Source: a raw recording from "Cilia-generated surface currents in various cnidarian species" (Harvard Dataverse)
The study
Live cnidarians of many groups (including corals, anemones, octocorals, hydrozoans, scyphozoans and cubozoans) were filmed after a concentrated suspension of fluorescent beads was applied, to trace any water movement along the body surface. There are usually three specimens or colonies per species, with no recorded treatments or controls.

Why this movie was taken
It is the recording of specimen #3 of Nausithoe punctata, a coronate scyphozoan with a tube-dwelling polyp and a medusa; the stage filmed is not recorded. Beads are 63-75 µm and appear as bright dots, clumps or clouds, or as discs when out of focus; glow makes them look larger. Cilia are not labelled and no tissue stain is recorded; tints depend on the lighting. It is a single magnified colour view under red fluorescence lighting. The animal's orientation, the µm/pixel scale and the time of bead application are unknown. The 300 frames are 0.1668 s apart, covering 16.0 to 65.9 s of a 140 s video (one frame in 5 kept, excerpt chosen for a steady view, dark margins cropped). Beads can also move by sinking, leftover flow or the animal's own movements, and can stick in mucus; whole-view shifts and focus or brightness changes may come from the camera or operator.

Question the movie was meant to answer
Do beads on or near the animal move along its surface, and if so where, in which direction and how steadily?

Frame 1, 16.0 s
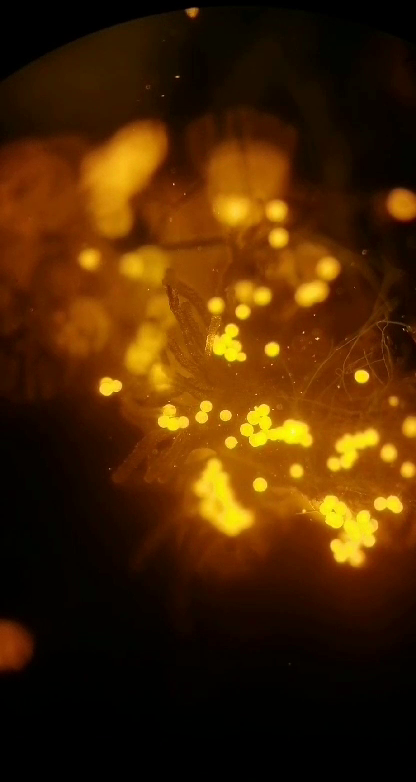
The animal is most likely at the polyp stage of Nausithoe punctata: slender, blunt-tipped processes fan out from a common area like a polyp's tentacle crown, some reaching into open water. In coronate polyps, a soft body lives inside a firm, chitin-containing tube and extends a ring of tentacles around a central mouth. The tube and mouth are not clearly identifiable here. Cnidarian tentacles typically catch prey with nematocysts, and muscle then bends or shortens them to bring food to the mouth. Epidermal cells in many cnidarians also carry cilia, which can drive water or mucus over the surface to clean it, transport food or thin the stagnant layer that limits gas exchange.

The experiment asks whether this surface produces such a flow. Beads of 63-75 µm, about as wide as a tentacle here, are heavy tracers, so only fairly strong transport or a moving mucus layer is likely to carry them; weak currents could go undetected.

At this moment the crown is at least partly expanded, with beads single and clumped among and over the tentacles. The clumps could be held by mucus or simply have settled together. Fine threads beside the crown may be algae or debris. One frame cannot show whether anything is being transported.

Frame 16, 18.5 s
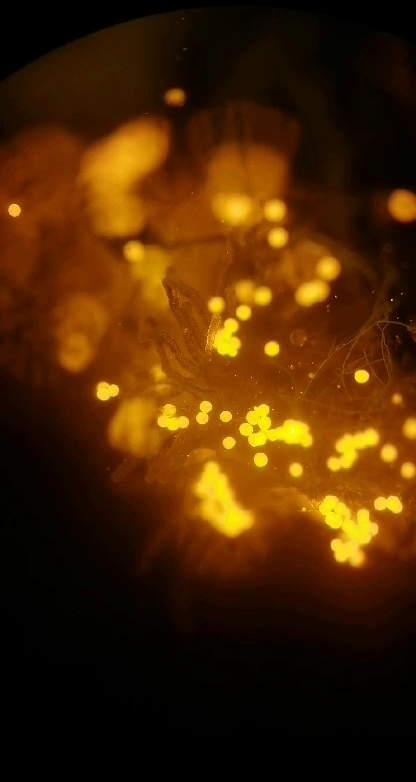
Water close to the polyp is converging on the row of beads. Tiny sharp specks on the upper-tentacle side of the row move with the general drift at about 0.6 bead diameters per second, while specks on the lower-clump side move against it at about 0.5, so both streams head for the row. One sharply focused bead between the large lower clump and the row goes the same way: it covers two bead diameters in 2.5 s, slowing from about 0.9 to 0.6 per second. Cilia on the epidermis or a sliding mucus layer could drive such a stream, but so could convection around a body warmed by the lamp. This bead is the first candidate for transport along the surface.

The crown itself shows no clear bending or shortening; another tentacle comes into view only because a bead clump in front of or behind it moves away. Most beads among the tentacles hold their places, so they are probably resting on the surface or held by mucus.

Blurred beads and clumps off the focal plane, some far from the animal, mostly drift the same general way at a few diameters per second, as sinking or leftover flow would carry them. One blurred bead near the upper masses instead moves about one diameter against that drift, so sinking alone is not enough.

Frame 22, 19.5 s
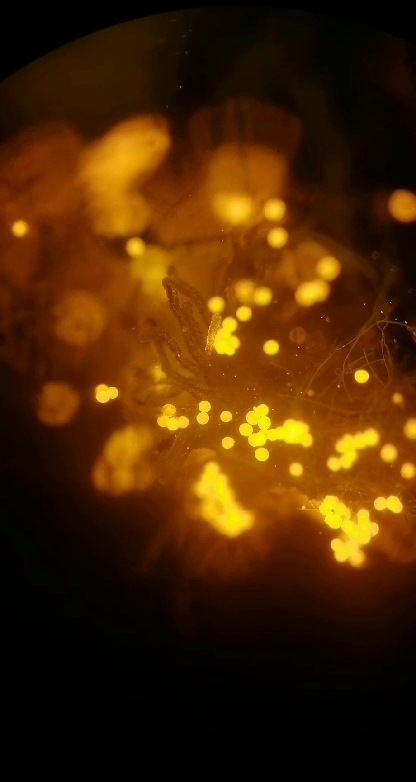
The polyp's tentacles keep their posture, with no visible bending or shortening, so muscle is not visibly moving the beads. The candidate bead between the large lower clump and the row still approaches the row, but covers only about 0.4 bead diameters in this second, roughly half its earlier pace. Specks still move toward the row from both sides, so the stream has not faded; the bead is probably slowing because water or mucus slows near the row, where neighbouring beads may also resist it. Its close neighbours stay almost still, so the stream does not dislodge beads already resting there.

Out-of-focus beads and a loose clump beside the crown keep drifting past it at up to about three bead diameters per second, faster than anything near the surface. Their sideways paths differ: some veer toward the animal, others away. That suggests sinking or leftover flow with some swirling, rather than a feeding current drawn toward the mouth.

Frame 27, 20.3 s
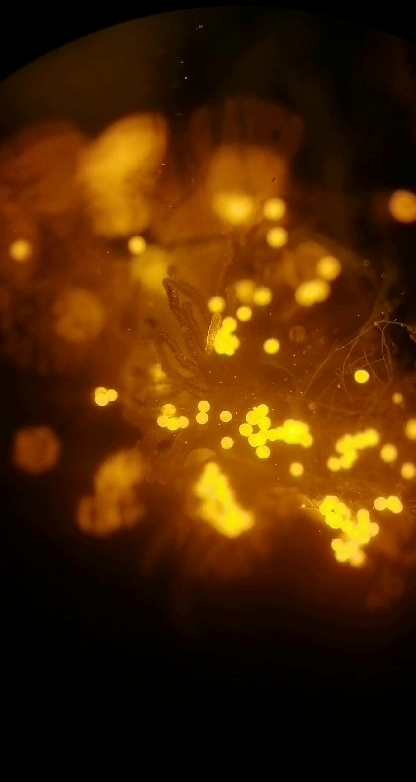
The polyp's tentacles again hold their posture, so muscle is not moving the beads. The candidate bead slows further, to about 0.25 bead diameters per second, and now appears to touch the edge of the row. Specks on the upper-tentacle side also keep heading for the row. A bead that slows while water still moves around it fits contact with other beads, or drag in mucus or slow water at the surface, whether cilia or another current brought it there.

Just outside the crown, the loose bead clump and a blurred disc move past and away from the animal at roughly three and four to five bead diameters per second. The clump shifts its lobes relative to each other as it travels, so it is probably turning or deforming, as uneven water flow could cause. Its passage uncovers thin, blunt tissue processes, probably more tentacles, which stay still beside it. Sinking and leftover flow remain likelier drivers than the polyp out there, and nothing here shows capture or movement toward a mouth.

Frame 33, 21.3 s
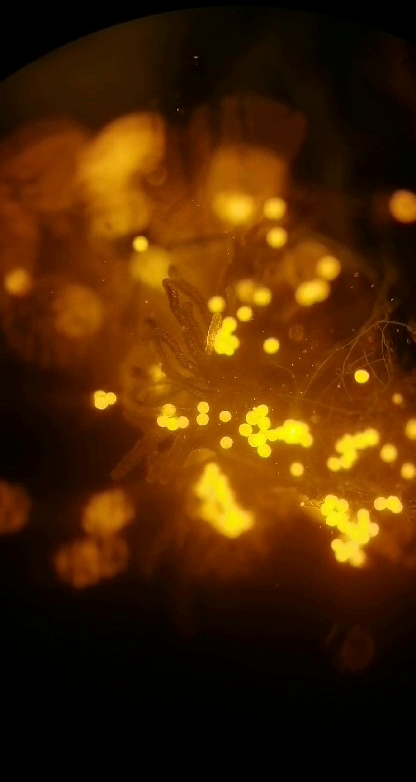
The polyp's tentacles still hold their posture, and the first candidate bead has practically stopped against the row. Specks still approach the row from both sides at roughly 0.4 to 0.5 bead diameters per second, so the stream continues; contact with other beads, mucus or the surface probably holds the bead.

A second bead, near the blurred masses beyond the upper tentacles, moves about a third of a bead diameter sideways, across the drift, while its neighbours stay put. It sharpens as it goes, so its depth is changing and it is probably in open water rather than on tissue; an eddy fits best. A three-bead cluster at the crown's edge slips slightly with the drift.

In open water, the loose clump moves at three to four bead diameters per second and its lobes draw apart. Tiny specks drift the same way at about two to three. If similar in density to the beads, such small particles should sink far more slowly, so leftover flow probably contributes alongside sinking. The clump's passage fully uncovers a straight, granular, blunt-tipped process, probably a tentacle; its visible part stays still over this second, so it is being revealed, not extended.

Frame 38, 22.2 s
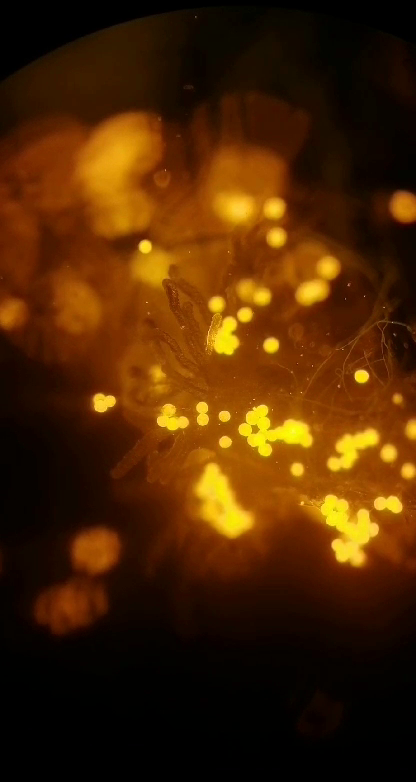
The polyp's tentacles still hold their posture, and the first candidate bead stays put against the row. It has travelled nearly three bead diameters to get there, so its creep was real transport that ended at the row, not a brief adjustment. Tiny specks still close on the row from both sides, while most resting beads do not move. A converging current near the surface therefore persists; ciliary beating, or convection around a warmed body, could sustain it.

The second bead, beyond the upper tentacles, keeps gliding sideways, again by about a third of a bead diameter and at an even pace. A faint, blurred ring nearby shifts the same way by a similar amount. If that ring is a separate particle at another depth, slow circulating water is a likelier shared cause than cilia on one patch of tissue, though a broad mucus sheet could also move both. The three-bead cluster at the crown's edge slips slightly farther with the drift, so it is probably only loosely held.

In open water, the clump's trailing part covers roughly 3.5 bead diameters per second and its leading part over four. The widening gap probably reflects uneven flow or sinking, carrying both away from the polyp rather than toward feeding surfaces.

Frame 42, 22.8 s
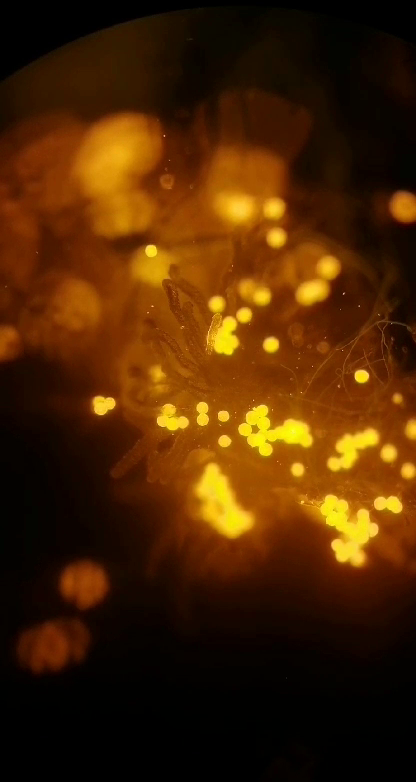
The polyp's tentacles stay still, and the bead beyond the upper tentacles now looks carried by water rather than by a steadily beating patch of epidermis. It moves about half a bead diameter in 0.7 s, roughly twice its earlier pace, and its path bends from purely sideways toward the general drift. The faint ring nearby bends and shifts by nearly the same amount. Two separate objects changing course together point to a slow eddy beside the crown, although one broad mucus sheet remains possible.

Most beads on the crown, including the first candidate below the row, barely move. Mucus or simple contact with the surface probably holds them. The three-bead cluster at the crown's edge slips slightly farther with the drift.

In open water, the two parts of the loose clump still separate, at roughly four and nearly five bead diameters per second. Both move away from the polyp, so sinking plus uneven leftover flow remains the better explanation than a feeding current.

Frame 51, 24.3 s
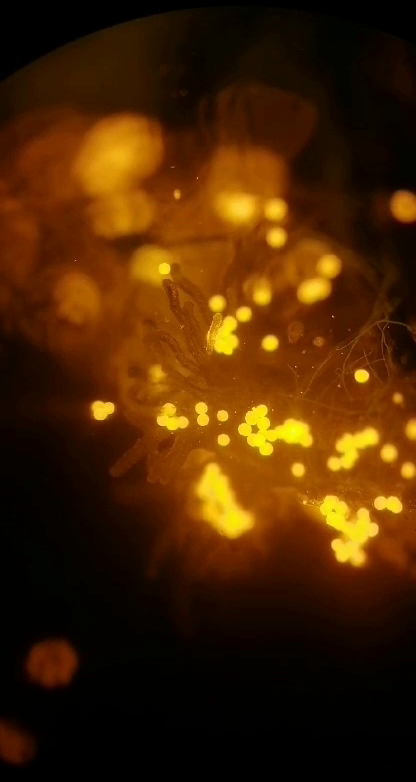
The polyp's tentacles keep their posture, while water probably carries a bead in toward them. The bead beyond the upper tentacles covers about 1.7 bead diameters in 1.5 s, faster than before. It travels diagonally with the general drift until it lies beside a tentacle tip in this view. The faint ring farther out follows a nearly parallel path and sharpens, so it is probably changing depth or turning. Their continued matched motion strengthens the case for an eddy over ciliary carriage. The bead does not stop at the tip, and the tentacle does not bend toward it, so neither adhesion nor a capture response is visible.

A blurred bead deeper in the crown also slides sideways by about one diameter, until it overlaps a neighbour. The surface beads otherwise mostly hold, and the three-bead cluster slips about 0.4 diameters with the drift.

In open water, the clump's two parts separate further at roughly 4.5 and 5.5 diameters per second, still heading away from the polyp.

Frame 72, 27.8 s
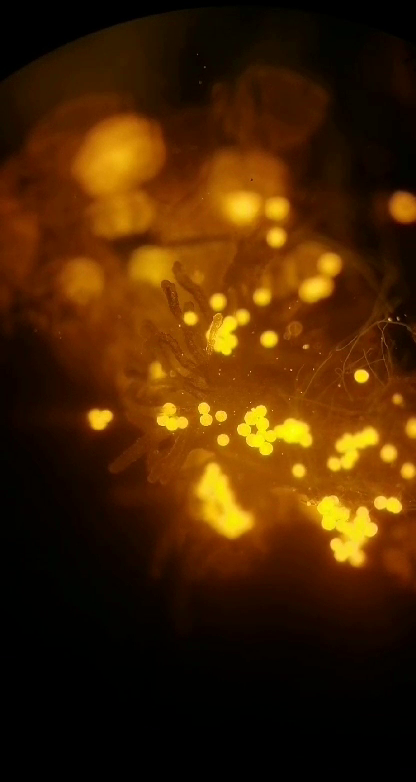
The polyp still shows no capture response, and water or sinking probably carries the tracked bead inward past the tentacle tips. It covers about 4.5 bead diameters in 3.5 s, slowing only slightly, passing one tip and ending between the tentacles and the bead-laden process deeper in the crown. It neither sticks nor visibly provokes bending. The outermost open-water process does shift, but only by about a quarter of a diameter and smoothly, as slow swinging or uncurling would; this is not grasping.

The fainter companion speeds up from roughly one to about two diameters per second, on a steeper path, and blurs. Their matched motion has therefore ended. That argues against one mucus sheet carrying both and suggests different water layers or sinking rates; drag near the tentacles could explain the bead's slower pace.

The three-bead cluster slips about 0.7 diameters with the drift and rearranges in projection, so it is probably turning while loosely held. Most other crown beads barely move. A blurred, striped body beyond the crown shifts slightly while nearby masses hold; the open-water clump showed similar dark bars when out of focus, so this is more likely a defocused group of beads than tissue. Both parts of the loose clump drift out of view.

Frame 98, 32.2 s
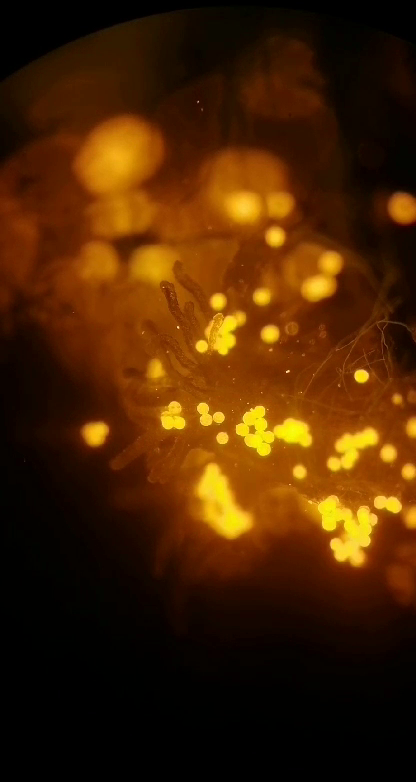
The polyp is slowly rearranging its tentacles: the outermost open-water process swings about a quarter of a bead diameter farther toward the upper tentacles, continuing the earlier shift. Slow muscle relaxation or passive swaying could do this, and no tentacle bends toward a bead. The tracked bead settles among the tentacles. It slows steadily from about one bead diameter per second to about a fifth, keeps roughly the same path, and ends beside the bead-laden process. Specks around it also head toward the row and slow as they near it, so slow water close to the tissue, or sticky mucus, probably brakes it. Firm attachment is not yet shown.

At the crown's edge, a four-bead group turns and compacts while a nearby blunt process becomes darker and clearer, so a small tentacle movement may be nudging it. The three-bead cluster keeps slipping with the drift, at about a quarter diameter per second.

Beyond the crown, the blurred striped body moves over two diameters against the drift and becomes notched as it leaves the view. Defocused bead clumps in open water carried the same dark bars, so it is more likely drifting beads than tissue. A blurred disc closer to the tentacles also moves against the drift, gaining speed. Sinking cannot explain either; an eddy could.

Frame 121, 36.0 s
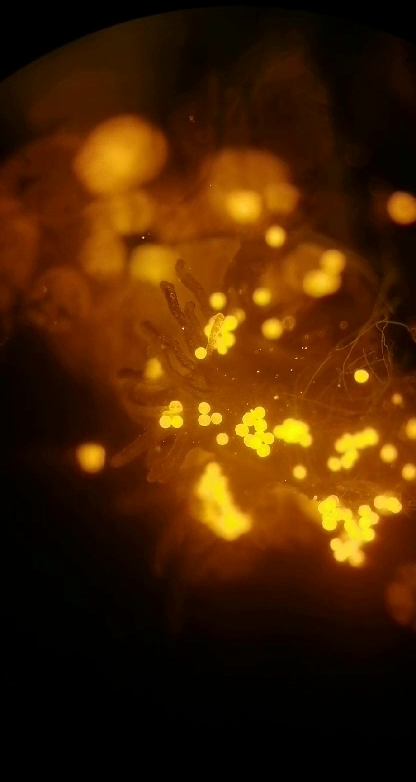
The polyp keeps unfolding slowly: the outermost open-water process swings a further fifth of a bead diameter, and the dark, folded tip above the four-bead group pushes outward by roughly 0.4. Relaxing muscle could let tentacles straighten this way, and there is still no grasping even with beads among them. The tracked bead is not firmly captured: it creeps about half a diameter more beside the bead-laden process, around 0.15 diameters per second, and becomes sharper, so its depth is probably changing. Specks pass it toward the row at roughly 0.5, so the stream probably pushes it slowly while contact or yielding mucus holds it back.

The three-bead cluster at the crown's edge speeds up from roughly 0.4 to 0.6 diameters per second and turns into a more compact outline, so my earlier "loosely held" now looks doubtful; it is more likely sinking or drifting free.

Beyond the upper tentacles, several blurred beads shift about half a diameter against the drift, while others nearby stay put. Slow tissue movement beneath them or an eddy could do this.

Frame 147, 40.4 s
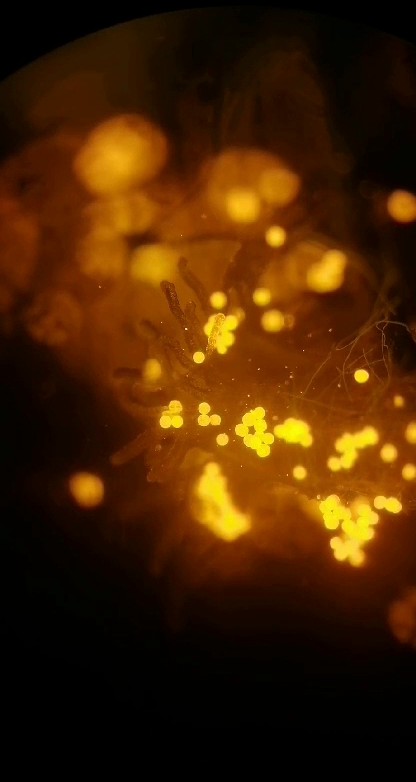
The polyp's crown is still opening slowly, neither grasping the beads nor brushing them off: the folded tip above the four-bead group extends about another 0.3 bead diameters, and the rear upper tentacle and outermost process each shift by about 0.2. The tracked bead keeps creeping beside the bead-laden process, covering about 0.4 diameters in 4.4 s, or roughly 0.1 diameters per second.

The water beside the tissue is more active than the resting beads suggest. Specks on the upper-tentacle side move toward the row at about 0.5 diameters per second and those on the lower-clump side move toward it from the opposite direction at about 0.3. Simple sinking or a one-way leftover current would not bring both streams together; ciliary pumping or convection could. Most large beads, including the four-bead group and the first candidate, stay nearly fixed, probably held by contact or mucus.

At the crown's edge, the three-bead cluster falls away at a steady 0.6 diameters per second and turns into a rounder outline, supporting free sinking or drifting.

Beyond the upper tentacles, a blurred disc, one bead of a nearby pair and another blurred bead move about half to one diameter against the drift while close neighbours hold still. Local tissue movement, a moving mucus strand or an eddy could do this; their contact with tissue is not visible.

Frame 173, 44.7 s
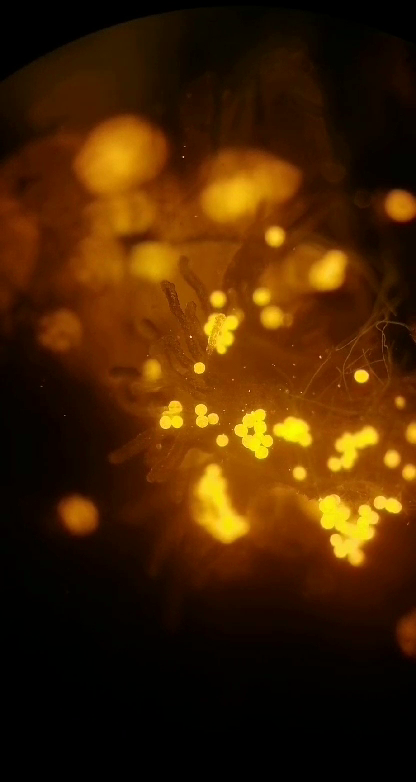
The polyp continues to spread its tentacles slowly, with the folded tip and the outermost process each moving about another 0.3 bead diameters, while most crown beads stay put. Specks still converge on the row from both sides, at about 0.5 diameters per second from the upper tentacles and 0.3 from the lower clumps, so a persistent current runs close to the animal although it does not carry the resting beads.

The tracked bead is not being captured. After almost pausing, it moves about 0.85 diameters in 4.3 s, roughly 0.2 diameters per second and twice its earlier pace, past the bead-laden process into the gap below it. Its path follows the specks toward the row, so the stream probably carries it after light contact or weak mucus let it go; sinking may contribute. The small trio below it shifts by only about 0.2 diameters.

The cluster drifting free outside the crown slows from about 0.6 to 0.45 diameters per second while blurring, so some of its motion may now be in depth.

Beyond the upper tentacles, the blurred disc moves about a diameter against the drift, also defocusing, while beads nearer the tentacles hold. Its changing depth favours an eddy over a bead fixed to tissue, although moving tissue or mucus remains possible.

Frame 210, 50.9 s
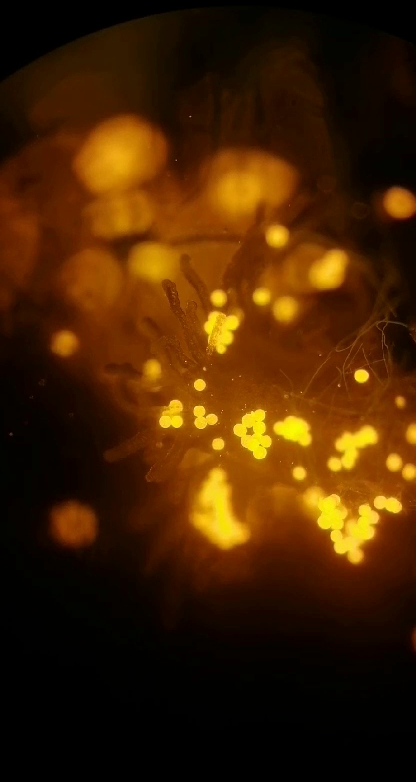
The polyp keeps opening part of its crown: the two open-water processes that had been shifting slowly move their tips outward by about 0.4 bead diameters in 6 s, while a neighbouring tip and the four-bead group stay put. Relaxing muscle could let them straighten and lengthen like this, though passive swaying is possible, and there is still no grasping response.

The tracked bead moves about 1.4 diameters toward the small trio. It speeds up from roughly 0.1 to 0.35 diameters per second, then slows to about 0.15 near the trio. Specks around it also slow on nearing the row, so it probably rides the same stream, held back unevenly by mucus or contact. The first candidate stays at the row. Its neighbour nearer the tentacles slips about 0.4 diameters outward and away from the row, then stops; since nearby tentacles are moving outward too, shifting tissue could carry it.

Outside the crown, the drifting cluster slows to about 0.15 diameters per second and blurs. Beyond the upper tentacles, one bead moves over a diameter against the drift, defocusing, while its neighbour holds: local flow or moving tissue or mucus remain possible.

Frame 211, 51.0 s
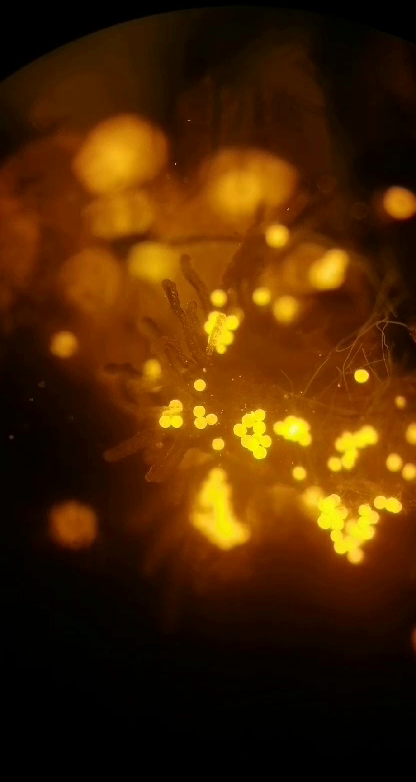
The polyp's crown does not visibly change in this 0.17 s. The tentacles hold their posture, including the two open-water processes whose tips had shifted outward. The tracked bead, the first candidate and the bead groups on the crown also stay in place. This is too short to test slow creep or muscle relaxation, but it rules out a sudden twitch or rapid surface sweep in the visible crown.

The water around the polyp is still moving: tiny specks beyond the upper tentacles and beside the crown shift with the general drift, at very roughly one to two bead diameters per second, while the blurred cluster outside the crown barely moves. Such small particles should sink slowly if their density is similar to the beads', so leftover flow probably still carries them. The cluster may lie in slower water or be moving mainly in depth. The specks' shared drift gives no sign of a current drawn toward the mouth.

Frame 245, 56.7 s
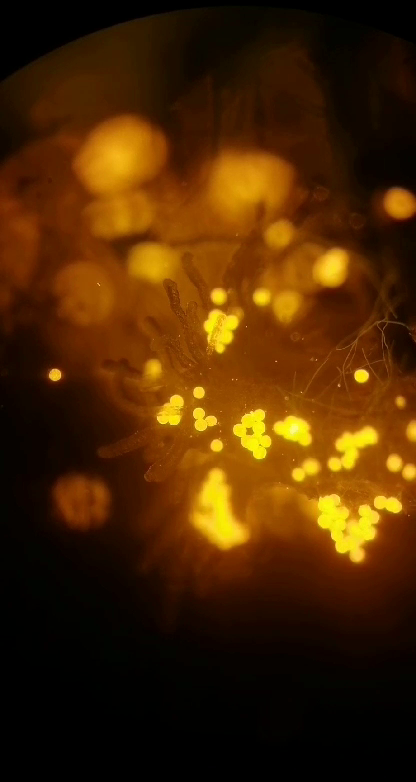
The polyp's crown stays expanded. The outermost open-water process extends its tip about another half bead diameter, so slow muscle relaxation or swaying continues. In the last second the four-bead group jumps up to 0.4 diameters and the process across it now overlies its lower beads, a brief tentacle shift rather than grasping. The tracked bead settles about 0.6 diameters toward the small trio, then almost stops.

The surrounding water probably circulates. The cluster outside the crown reverses, moving about two diameters against its former path, gaining speed and blurring. Meanwhile a nearby single bead drifts the opposite way at 0.25-0.5 diameters per second and sharpens. My "free sinking" explanation for the cluster is therefore inadequate; an eddy, perhaps convection from the lamp, fits better, though cilia could contribute.

Between the two lower clumps, a blurred bead moves steadily against the drift, about 0.4 diameters per second, until it lies beside a nearly still bead. Tiny specks on this side of the row creep the same way, and those on the upper-tentacle side still come down to meet them, so the converging stream near the animal probably carries it. Cilia or convection could drive that stream.

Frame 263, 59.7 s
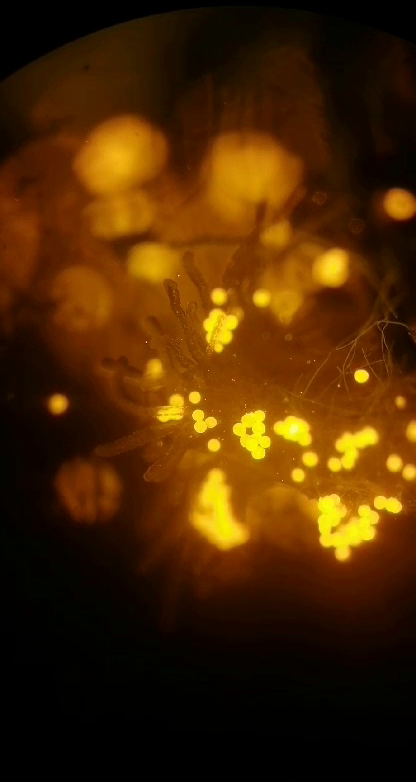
The polyp's crown stays expanded, with small local shifts but no grasping. The outermost open-water process extends its tip roughly another 0.2 to 0.3 bead diameters, and the process crossing the four-bead group slides farther over it, so slow muscle relaxation or swaying probably continues. The tracked bead leaves its pause and moves about 0.4 diameters, now partly outward as well as toward the trio; the first candidate's neighbour nearer the tentacles edges outward too, but the trio holds. Slightly moving tissue or mucus could shift both without a ciliary sweep.

The lower part of the clump farthest from these tentacles swings sideways by about one diameter between 57.7 and 58.2 s, then stops. Steady cilia would not move in one step; slipping contacts, a yielding mucus strand or a tissue twitch would.

Outside the crown, the single bead speeds up to about 0.8 diameters per second and blurs, while the cluster still moves the opposite way, supporting circulating water. The bead between the two lower clumps continues against the drift and sharpens, so its depth is probably changing. Specks beside it move the same way, which favours a stream of water over a mucus film as its carrier.

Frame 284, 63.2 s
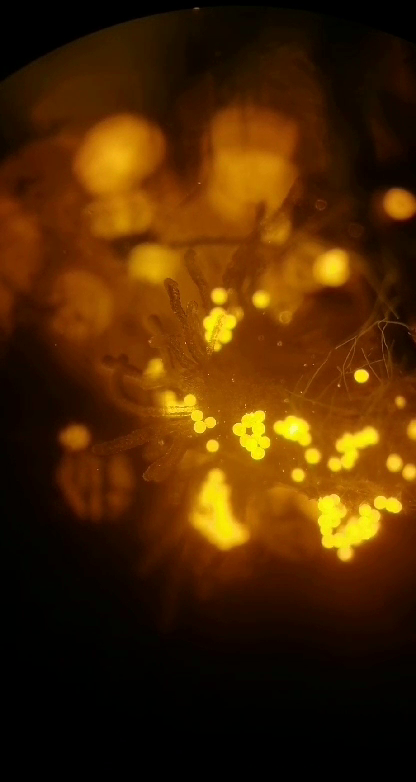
The polyp holds its crown open, but the four-bead group is not firmly fixed to it. Beads partly hidden behind the crossing tentacle process shift inward by up to about one diameter, mostly by 61.4 s; after 62.1 s an upper bead slides outward and blurs. This opposite movement suggests the group is turning against tissue or mucus, perhaps rolled by a slight tentacle shift, although cilia could help turn it.

The tracked bead creeps outward about 0.4 diameters, mainly between 60.4 and 62.1 s, then nearly stops beside this group while the trio holds. Yielding mucus or gentle tissue movement could share the cause; it is no crown-wide sweep.

The single outside bead travels about three diameters at a steady 0.9 per second, losing its movement toward the crown as it nears the outermost tentacle tip. Meanwhile the cluster almost stops but blurs, and a blurred disc far beyond the upper tentacles moves about two diameters against the drift. Depth-dependent circulation fits best. The bead between the lower clumps slows to about 0.15 diameters per second as it nears the row. Specks still move toward the row from both sides, so the stream has not stopped; water or mucus is probably slower there.

